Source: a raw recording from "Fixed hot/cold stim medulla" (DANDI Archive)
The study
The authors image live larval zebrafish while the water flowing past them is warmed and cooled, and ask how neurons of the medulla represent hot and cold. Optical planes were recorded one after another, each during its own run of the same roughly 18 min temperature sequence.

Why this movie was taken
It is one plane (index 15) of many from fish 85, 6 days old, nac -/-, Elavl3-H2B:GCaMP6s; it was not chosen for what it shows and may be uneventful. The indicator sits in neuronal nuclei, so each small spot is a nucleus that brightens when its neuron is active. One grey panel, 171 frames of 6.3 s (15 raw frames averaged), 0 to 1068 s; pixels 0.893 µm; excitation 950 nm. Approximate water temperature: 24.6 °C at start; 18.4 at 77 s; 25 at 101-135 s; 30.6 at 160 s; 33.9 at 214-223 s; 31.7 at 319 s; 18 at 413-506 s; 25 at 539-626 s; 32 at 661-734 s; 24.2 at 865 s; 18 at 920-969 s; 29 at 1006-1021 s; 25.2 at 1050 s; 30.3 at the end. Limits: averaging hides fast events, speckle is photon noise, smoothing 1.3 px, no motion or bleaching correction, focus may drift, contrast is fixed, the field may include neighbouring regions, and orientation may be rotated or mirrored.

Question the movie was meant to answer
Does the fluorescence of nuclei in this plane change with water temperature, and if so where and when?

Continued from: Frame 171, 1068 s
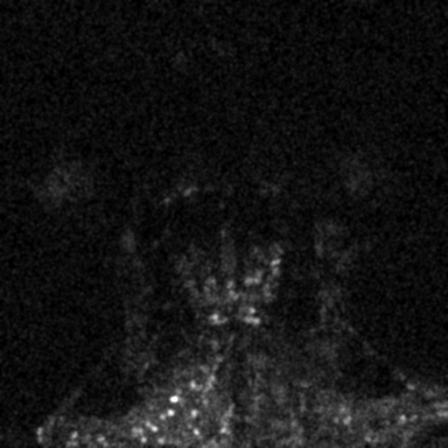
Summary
A larval zebrafish takes on the temperature of its water, so its hindbrain must turn thermal input, relayed in other work from trigeminal and somatosensory neurons, into suitable swimming. Here nuclear GCaMP6s reports slow calcium changes in the ventral hindbrain. Each of three coolings (to 77, 413 and 920 s) recruited neurons of the rostral broad tissue first, then a bilateral transverse row in the midline column. Nuclei in a lateral ganglion-like cluster also lit in each cold period and stayed almost silent in the warm. During the cold holds much of this activity adapted, while a curved chain in the broad tissue and some lateral-edge nuclei lasted longer. Rewarming silenced most of it each time. Warming brought up a different pattern: short rows, a chain at one column edge and mainly one side of the broad tissue (163, 207-220, 647-653 and 1068 s). A related but more bilateral response came at 1005 s, and steady warmth evoked little. Column and broad tissue also burst together at steady temperature (471, 609, 722, 936 and 967 s), probably through arousal or swimming. Focus drifted with water temperature.

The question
Yes, for populations; only partly for single neurons. The cold or cooling response is best supported: it recurred in all three coolings (57-75, 396-408 and 898-905 s), ended with rewarming (88-107, 528-540 and 980-986 s), and the same fish's neighbouring plane repeated it in its own run. The ganglion-like cluster followed cold and ignored the 471, 609 and 722 s bursts, as a sensory input should. The warming pattern recurred in every warming from 25 °C or above and again from 18 °C; two more dorsal planes of this fish also brightened at these times. In the column, warming nuclei hardly overlapped with the repeated cold ones, although the depth in view also differed. Tonic cold signals are plausible; sustained heat coding is weak, resting on single nuclei. The arc dimmed with every warming, but its brightness followed focus more closely than temperature.

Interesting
1. Different nuclei of the ganglion-like cluster led in each cooling. Cold-sensing neurons may take turns through adaptation, or depth may bring new cells into view. Confidence is high that the cluster prefers cold, low on why its members change. Volumetric imaging over repeated identical coolings, with a ganglion marker, would test this.

2. Bursts differ with temperature: at 18 °C (471, 936 and 967 s) they used the cold row and faded slowly, while at 25 and 32 °C (609 and 722 s) they ended within one to two frames and used a different pattern. Cold may prolong or redirect arousal or motor activity. Confidence is moderate that the bursts are real, low on their cause. Separate runs also burst at 578-609 s, so an unrecorded cue is possible there. Simultaneous tail tracking, then paralysis with motor-nerve recording, would separate sensory from motor drive.

3. A tenth of the broad-tissue response was reached near 23 °C in the second cooling, which fell continuously from 32 °C, but near 20-21 °C in the other two, which began near 24-25 °C. The recruitment threshold may depend on recent temperature or rate. Confidence is low, as temperatures are interpolated and focus moves. Ramps of varied rate and starting temperature, with a depth-stable nuclear label, would test it.

